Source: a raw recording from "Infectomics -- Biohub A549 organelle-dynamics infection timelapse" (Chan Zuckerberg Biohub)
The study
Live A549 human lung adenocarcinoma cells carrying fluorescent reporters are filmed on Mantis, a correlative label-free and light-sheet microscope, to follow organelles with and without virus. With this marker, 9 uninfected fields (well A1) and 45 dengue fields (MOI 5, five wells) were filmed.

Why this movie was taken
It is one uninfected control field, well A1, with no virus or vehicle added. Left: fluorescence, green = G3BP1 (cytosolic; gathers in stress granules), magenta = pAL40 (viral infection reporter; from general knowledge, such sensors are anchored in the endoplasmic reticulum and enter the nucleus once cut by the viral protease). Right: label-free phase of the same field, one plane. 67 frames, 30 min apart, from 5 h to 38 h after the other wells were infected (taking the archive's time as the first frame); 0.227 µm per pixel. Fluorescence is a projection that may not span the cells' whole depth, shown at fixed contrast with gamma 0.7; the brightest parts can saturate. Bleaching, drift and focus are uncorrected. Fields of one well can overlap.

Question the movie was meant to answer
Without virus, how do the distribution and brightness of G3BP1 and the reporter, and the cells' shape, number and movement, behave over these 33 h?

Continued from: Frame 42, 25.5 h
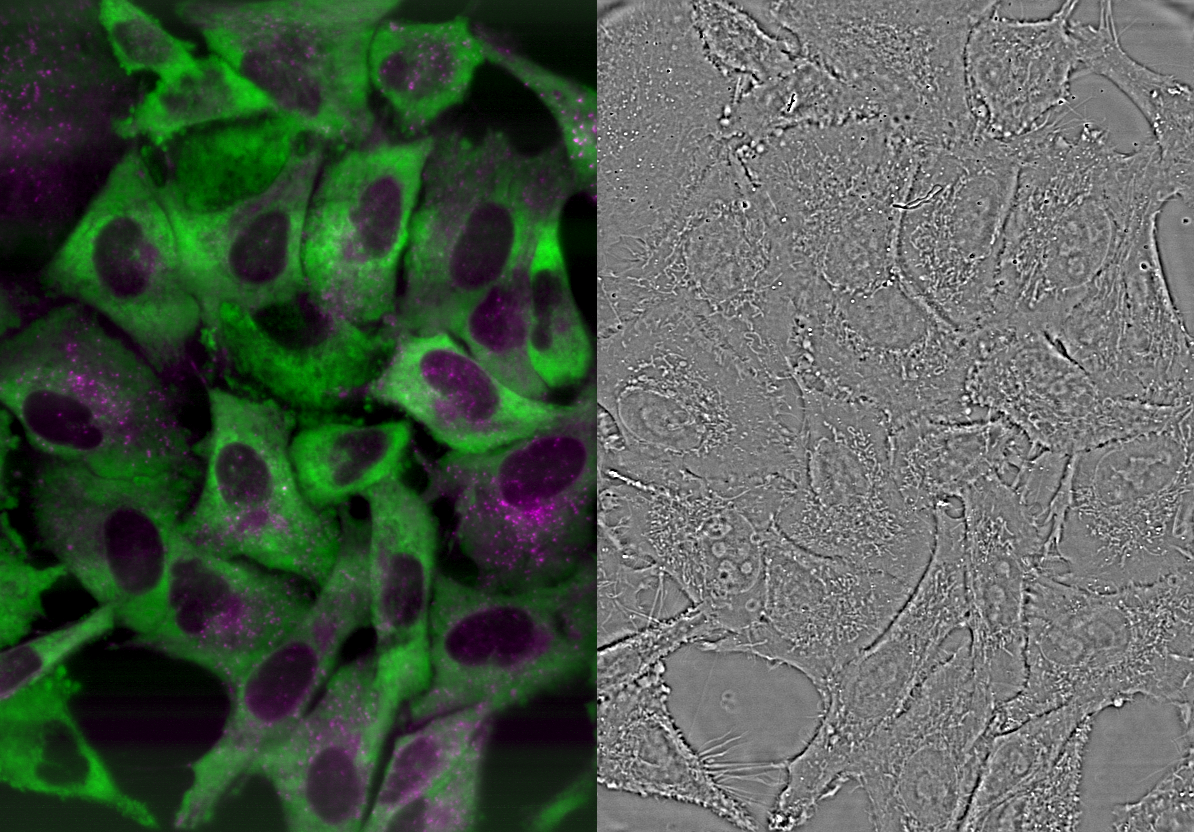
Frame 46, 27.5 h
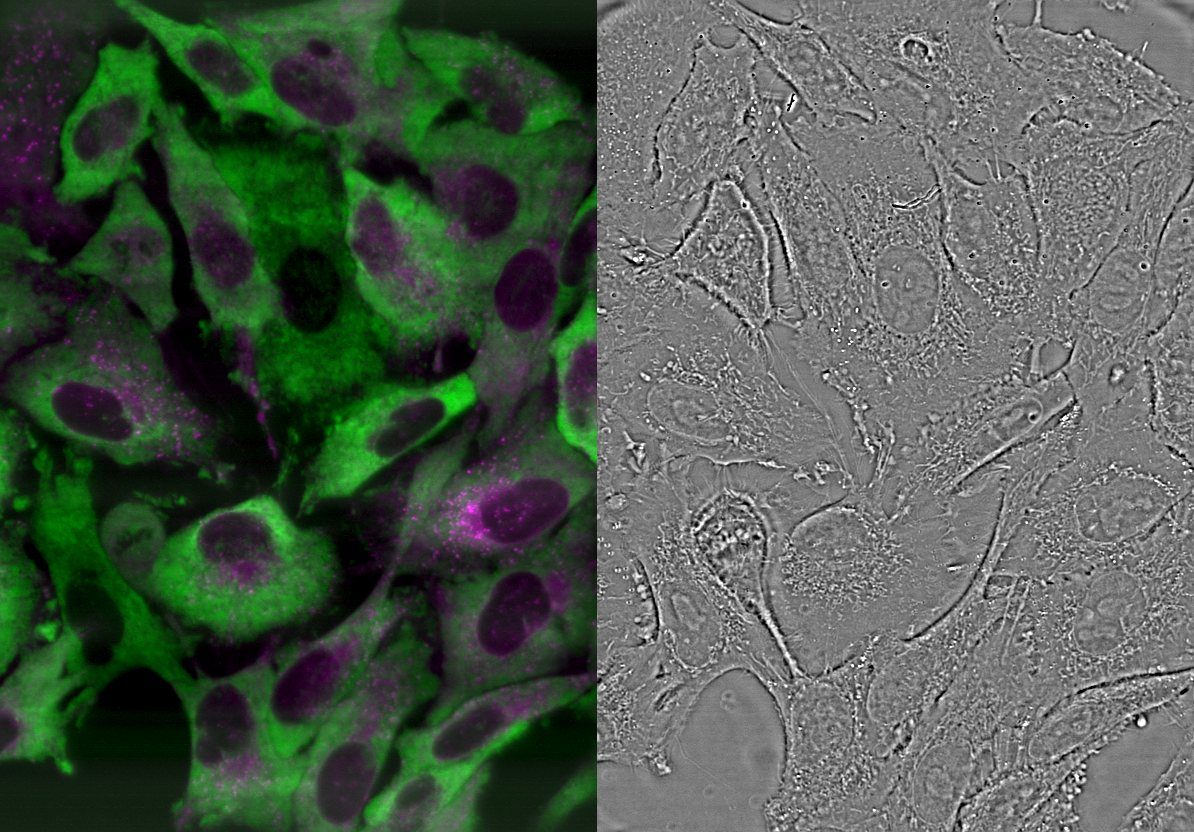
A fourth cell is probably entering mitosis. It is one of the two cells that had travelled with apposed nuclei, now beside the central fan-shaped cell: spread, with several visible nucleoli, at 25.5 h and still flat, with a large, clear nucleus, at 27.0 h. By 27.5 h it has rounded into a dim, refractile body with a thin tail, and G3BP1 has entered most of its former nuclear area. Its low signal again fits height above the imaged depth, but detachment or death stays possible until it divides. Its former partner stays flat with an intact nucleus; nuclei sharing one cytoplasm usually enter mitosis together, so these were two cells. Above it, another cell contracts into a sharp triangle and its nucleus blurs; this could be mitotic entry or simply thickening.

As its neighbours shift off it, the large reporter-poor cell proves to be one continuous cell, its nucleus clear from 26.5 h. The central cell slides down and spreads a thin, smooth lamella; its speckled G3BP1 matches granular, organelle-rich cytoplasm in phase, not clear stress granules.

The upper pair respread with clear nuclei, consistent with, but not proving, sister cells. A neighbour there holds a G3BP1-free, refractile vacuole from 26.5 h. Reporter clusters remain beside nuclei, without convincing nuclear filling.

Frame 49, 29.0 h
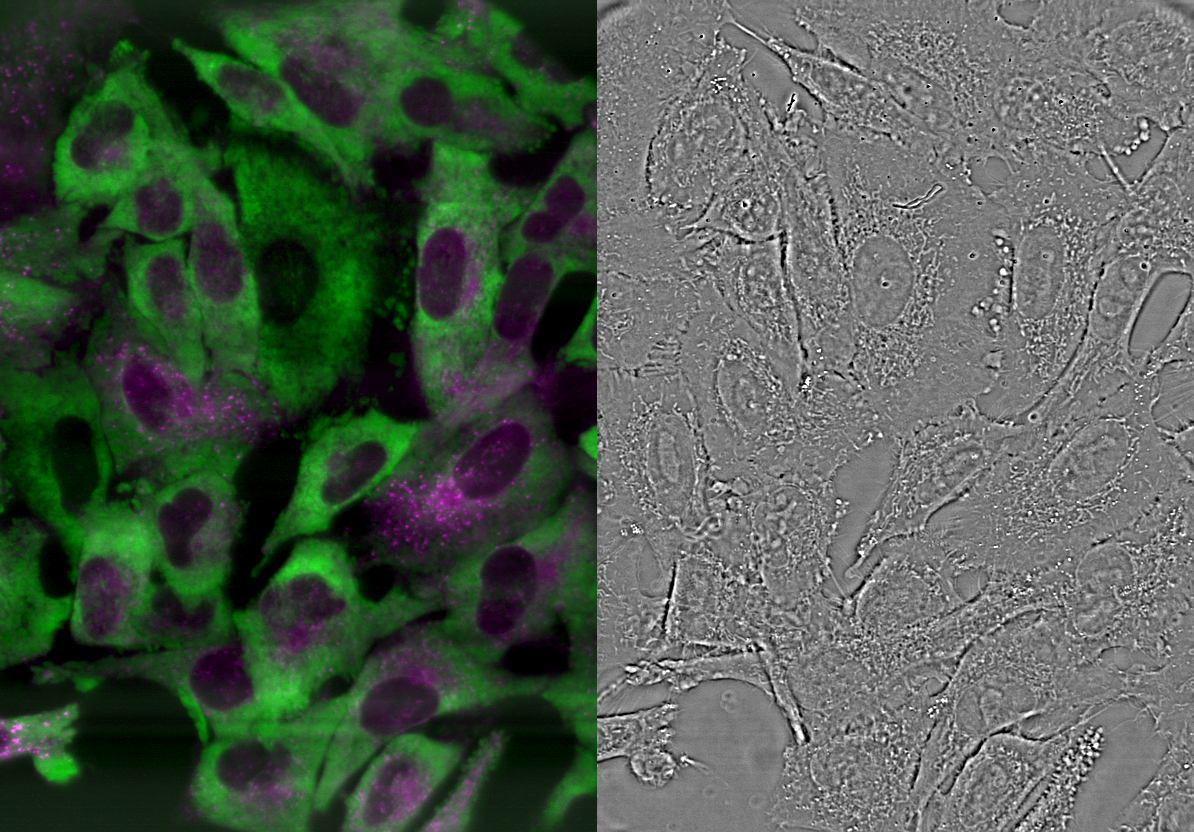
Division peaks here: two cells complete mitosis and a third probably does, with no stress response. The dim body beside the fan-shaped cell was already near metaphase at 27.5 h, since a narrow band, probably aligned chromosomes, excludes G3BP1. By 28.0 h its probable daughters lie on either side of that neighbour, settling the death-or-mitosis question. The contracted triangular cell rounds by 28.0 h, with a plate-like bar in phase, and by 28.5 h is two daughters that respread with clear nuclei. On the upper right, a spread cell becomes a dim refractile body at 28.0 h, and two cells occupy its place by 28.5 h; no furrow was caught. The clustering may be chance or shared cell-cycle timing.

Several new nuclei are lobed, perhaps from incomplete merging of chromosome masses or uneven segregation.

The fan-shaped cell narrows and pulls in its lamella, opening a gap. G3BP1 forms no clear granules, and reporter shows no convincing nuclear filling, even after these divisions.

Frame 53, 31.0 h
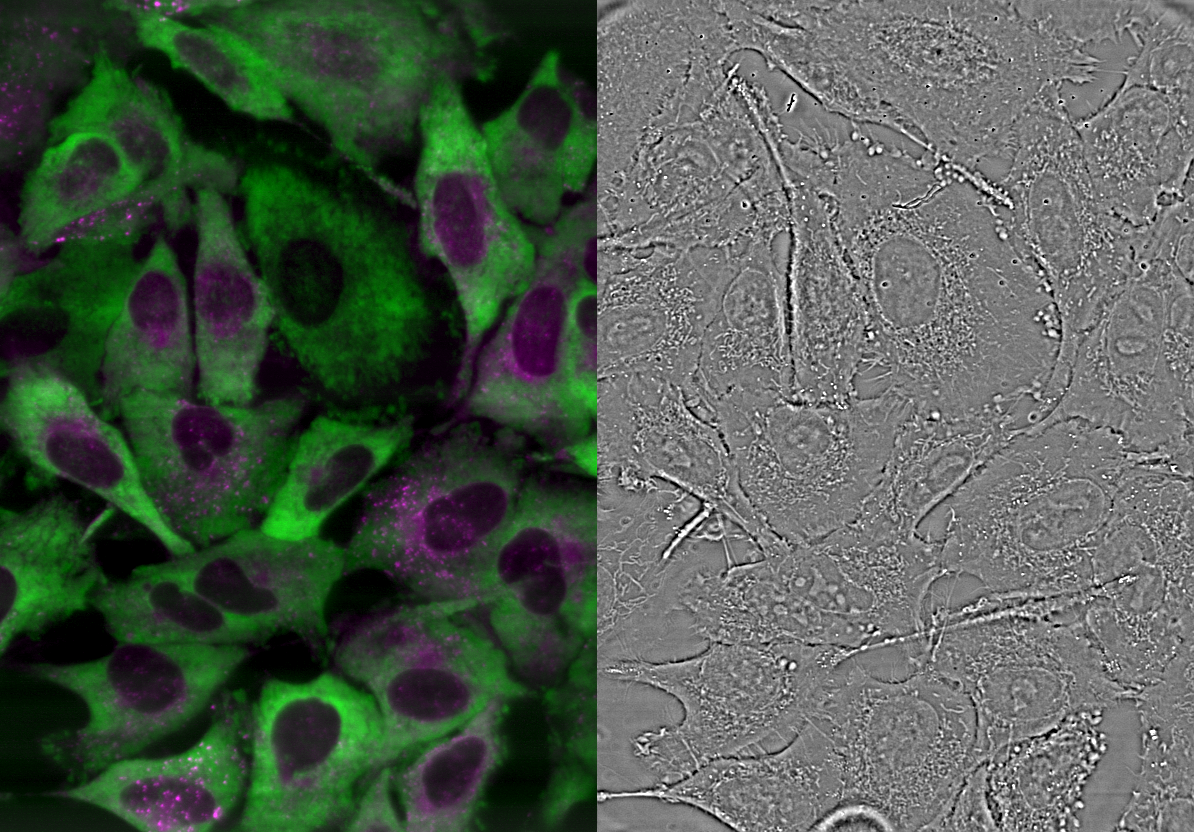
The uninfected culture shifts mostly from dividing to respreading. In the lower left, the two daughters of the cell that rounded at 27.5 h, both with lobed nuclei, come to lie side by side by 30.0 h. At 31.0 h no boundary between them is visible. Regression of the cytokinesis furrow could make such a binucleate cell, but sisters still joined before abscission, or simply overlapping, would look the same.

The G3BP1-rich neighbour's nucleus changes from indented and partly veiled to large, smooth and clear, consistent with nuclear growth or loss of overlying cytoplasm. A cell to the left narrows into a spindle, while the large reporter-poor cell pushes a thin lamella toward its right-hand neighbours.

In the central reporter-rich cell, puncta disperse as it broadens, suggesting vesicle redistribution. The bottom-left blebbing cell spreads and loses most of its blebs. Puncta over its nucleus remain discrete, so they are not evidence of cleavage. At 31.0 h a rounded, strongly refractile cell appears at the lower border; it may be mitotic or detached, and too little of it is in view to tell. No clear stress granules form.

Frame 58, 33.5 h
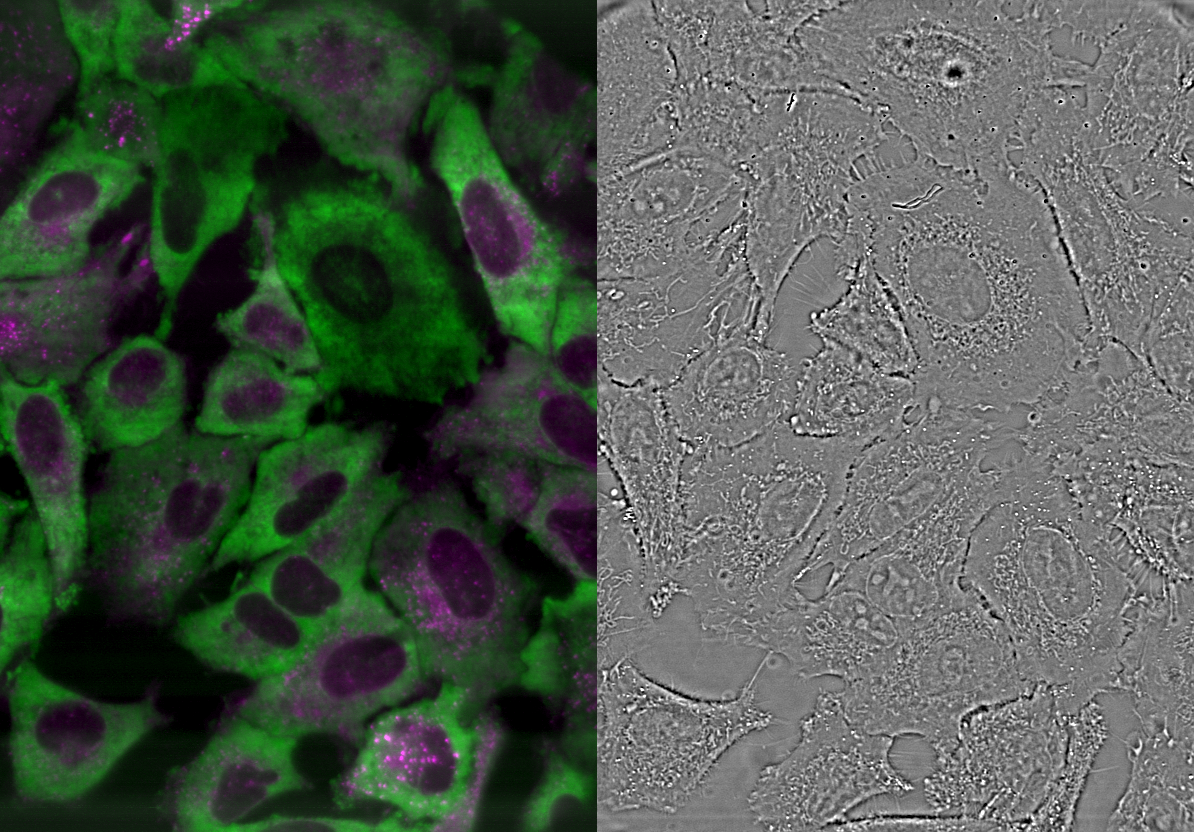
Another uninfected cell completes mitosis while its neighbours rearrange. The narrow reporter-positive cell beside the large reporter-poor cell rounds by 31.5 h, with fibres anchoring it and G3BP1 over its former nuclear area. It is strongly refractile at 32.0 h, and by 32.5 h two bodies touch. The lower blebs and already has a nuclear profile; the upper stays dim, probably because it sits higher. By 33.5 h both have respread around nuclei that exclude most G3BP1. The rounded cell at the lower border is still there at 31.5 h and has gone by 32.0 h; no furrow was caught, so its division is only possible.

A G3BP1-rich, reporter-poor left-hand cell crawls toward the gap and fans out above it by 33.5 h. The tapered left-hand cell contracts and blebs at 31.5–32.0 h, then re-elongates, again favouring reversible cortical tension over injury. The two sister nuclei turn together in what still looks like one cytoplasm, so binucleation and tight apposition both remain open.

Weak, diffuse reporter overlies some nuclei: the mother had it at 31.0 h and both daughters do now. It stays close to the level of the surrounding cytoplasm, so without virus it is baseline, not cleavage. No clear stress granules form.

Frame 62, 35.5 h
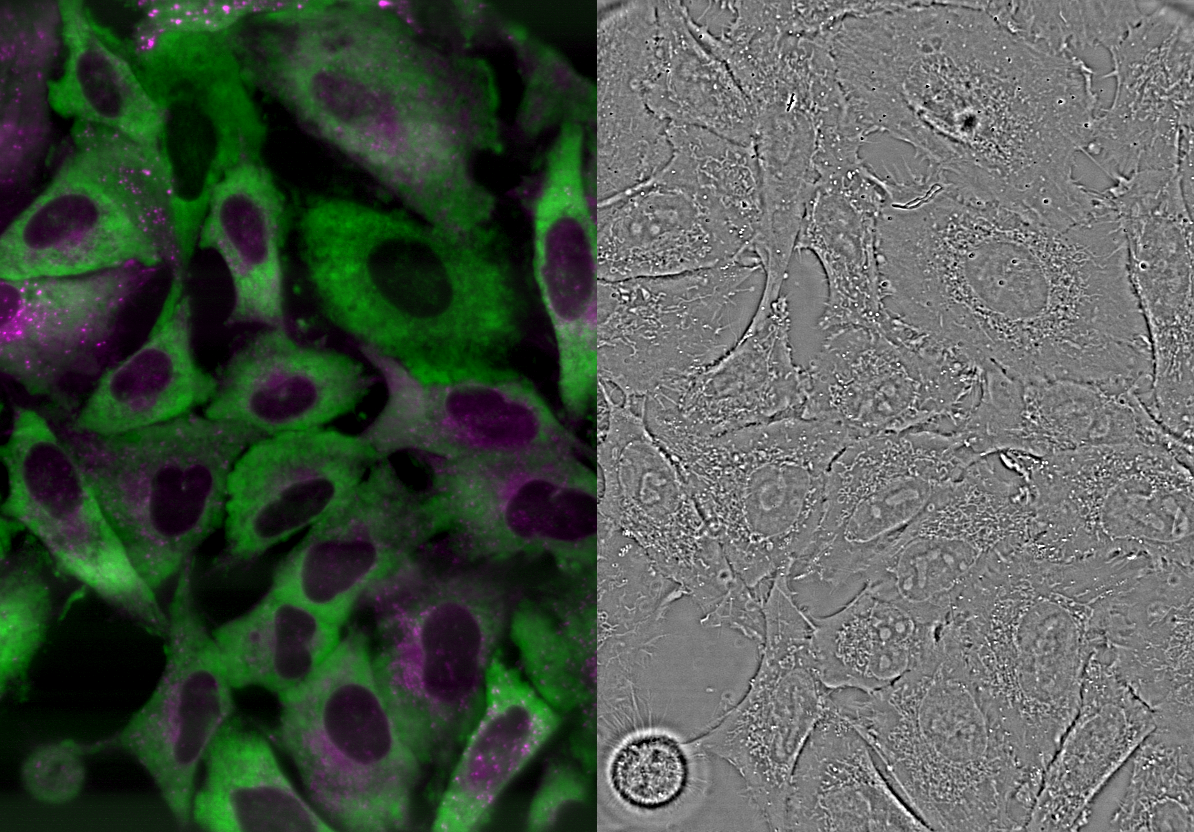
A cell at the lower left probably enters mitosis while its neighbours repack. It is still spread with a clear nucleus at 34.5 h. By 35.0 h it has rounded on a short tether and G3BP1 covers its former nuclear area; by 35.5 h it is a smooth, strongly refractile sphere. Its dim G3BP1 again suggests height, but without a plate or furrow, detachment or death remains possible.

The recent daughters separate: one elongates and climbs beside the large reporter-poor cell, the other spreads below. The large cell draws in its edges. G3BP1 dots outside them at 35.0 h match marginal beads in phase, so they are probably blebs or retraction remnants. A right-hand neighbour extends a process beneath it. The lower-right reporter-rich cell blebs at 34.0 h, then elongates smoothly.

The paired nuclei from the 27.5–28 h division draw apart into separately shaped cell bodies, so they more likely belong to sisters that stayed apposed after division than to one binucleate cell. No clear stress granules form, and weak nuclear reporter stays within baseline.

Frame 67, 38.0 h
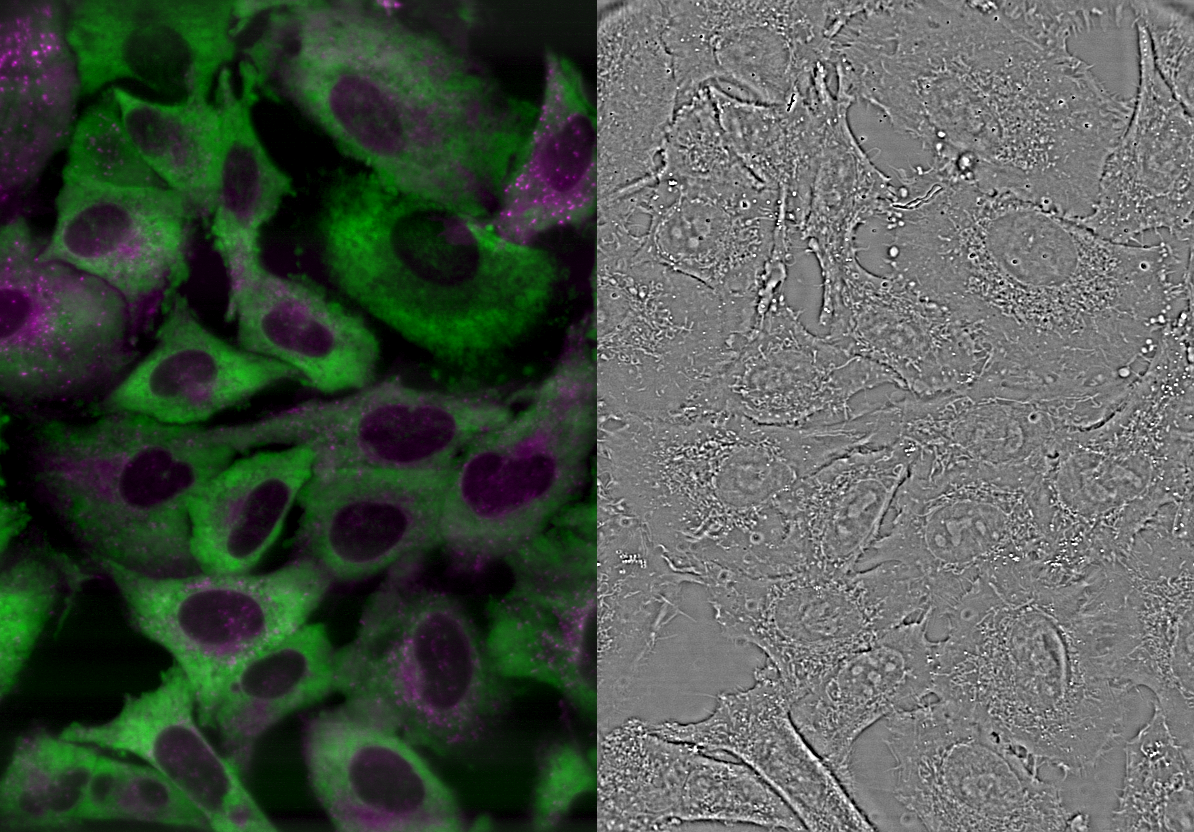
The rounded lower-left cell divides, settling the death-or-mitosis question. A bar crosses it at 36.0 h, probably its metaphase plate, and two refractile bodies lie side by side at 36.5 h. By 37.0 h they are flattening. Several small G3BP1-free profiles there at 38.0 h could be lobed daughter nuclei or nuclei of overlapping cells.

The tapered left-hand cell crosses the gap: it stretches downward at 36.0 h, its nucleus follows by 36.5 h, and it drops its tail and spreads by 37.5 h. The sisters of the 27.5–28 h division are now clearly two cells, their cytoplasms separating from 37.0 h, about 9 h after their mother divided; lasting adhesion or late abscission could have kept them together.

The large reporter-poor cell, the same one that stood alone at 5 h, has spread and retracted for 33 h without dividing. It retracts again, leaving G3BP1-containing dots that match refractile beads outside its edge, likely membrane remnants rather than stress granules. Reporter at its nuclear edge appears as a reporter-rich neighbour slides over it.

Over 33 h, uninfected cells thus divide, crawl and bleb reversibly without clear stress granules, while patchy puncta and weak nuclear reporter form the baseline for the dengue wells.

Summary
G3BP1 stays dispersed while translation runs normally and condenses with mRNA when initiation stalls; the pAL40 reporter probably stays outside the nucleus until viral protease cuts it, as in a published ER-anchored dengue reporter (PMC9640912). Without virus, neither response clearly appeared between 5 and 38 h. The A549 cells instead grew from scattered groups covering about 60% of the field into a patchy, nearly continuous sheet (about 85% at 20.5 h, over 95% by 33.5 h). They crawled, exchanged neighbours and blebbed reversibly. One large G3BP1-rich, reporter-poor cell can be followed throughout without dividing: isolated and blebbing at 5 h, it repolarised away from a new contact at 11–13 h, spread smoothly by 14.5 h, and blebbed again only on its free front at 16.5–17.5 h.

Seven divisions are well supported, near 7–8.5, 16.5–18, 23–24.5, 27.5–28, 28–28.5, 31.5–33.5 and 35–37 h; an eighth, at 28–28.5 h, is probable. Rounded cells at the borders near 25 and 31 h may be two more. At mitosis cells rounded and G3BP1 entered the former nuclear area, as expected after envelope breakdown, then most was excluded again in daughters. Dimming of rounded cells probably reflects height above the imaged depth. A shared 17 µm jump at 24.5–26 h was stage movement, since other fields showed it too.

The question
The movie answers most of it for this field. G3BP1 remains diffuse without clear stress granules (5, 20.5, 38 h); its bright dots lie mainly at cell edges, where phase shows blebs or remnants. Reporter stays patchy, with a median nuclear level about 0.7–0.8 of that around the nucleus in every period and no sustained filling. One dengue field (well B3) shows the readouts can respond: there many nuclei fill with reporter to several times the surrounding level by 16.5 h, and some cells carry clusters of cytoplasmic G3BP1 dots by 27.5 h. That makes the negative result here meaningful, although small granules could be missed and many nuclei were measured repeatedly.

Field-average G3BP1 was steady to about 24.5 h, then fell by roughly a quarter by 38 h; reporter puncta shrank from about 3% to under 1% of cell area. Puncta also declined in three other fields of the well, but G3BP1 fell less there, so bleaching, thinning, dilution and cell turnover cannot be separated. Blebbing cells give way to mostly smoother, spread ones. Divisions show proliferation, but cells crossing the borders prevent a growth rate, and the remaining fields were not analysed for behaviour.

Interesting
1. Blebbing falls as cells make contact and spread, and often returns on a free edge or after detachment (14.5, 16.5–18, 19, 23.5–25.5 h). Adhesion may lower cortical contractility. Confidence is moderate, because time after plating is a confounder and isolated cells also smooth. Test by varying density and matrix, imaging myosin and membrane, and inhibiting ROCK.

2. Reporter forms puncta without virus, and one daughter kept more of them after the 18 h division. This could mean aggregation or lysosomal turnover with uneven inheritance. I am confident of the puncta and their decline, less so of their identity or inheritance. Test with ER and lysosome markers, a protease-dead reporter and three-dimensional tracking through division.

3. Many nuclei are lobed, several soon after division (29 h), and one cell carried a small G3BP1-free body beside its nucleus from about 11 h until it divided at 23 h, probably a micronucleus or nuclear lobe. Chromosome missegregation is possible, but lobing existed at 5 h. Apparent binucleate cells misled here: one partner of an apposed pair entered mitosis alone at 27.5 h, and its two daughters then lay side by side for hours before parting. Confidence in the cause of lobing is low. Test with H2B, lamin and membrane reporters.

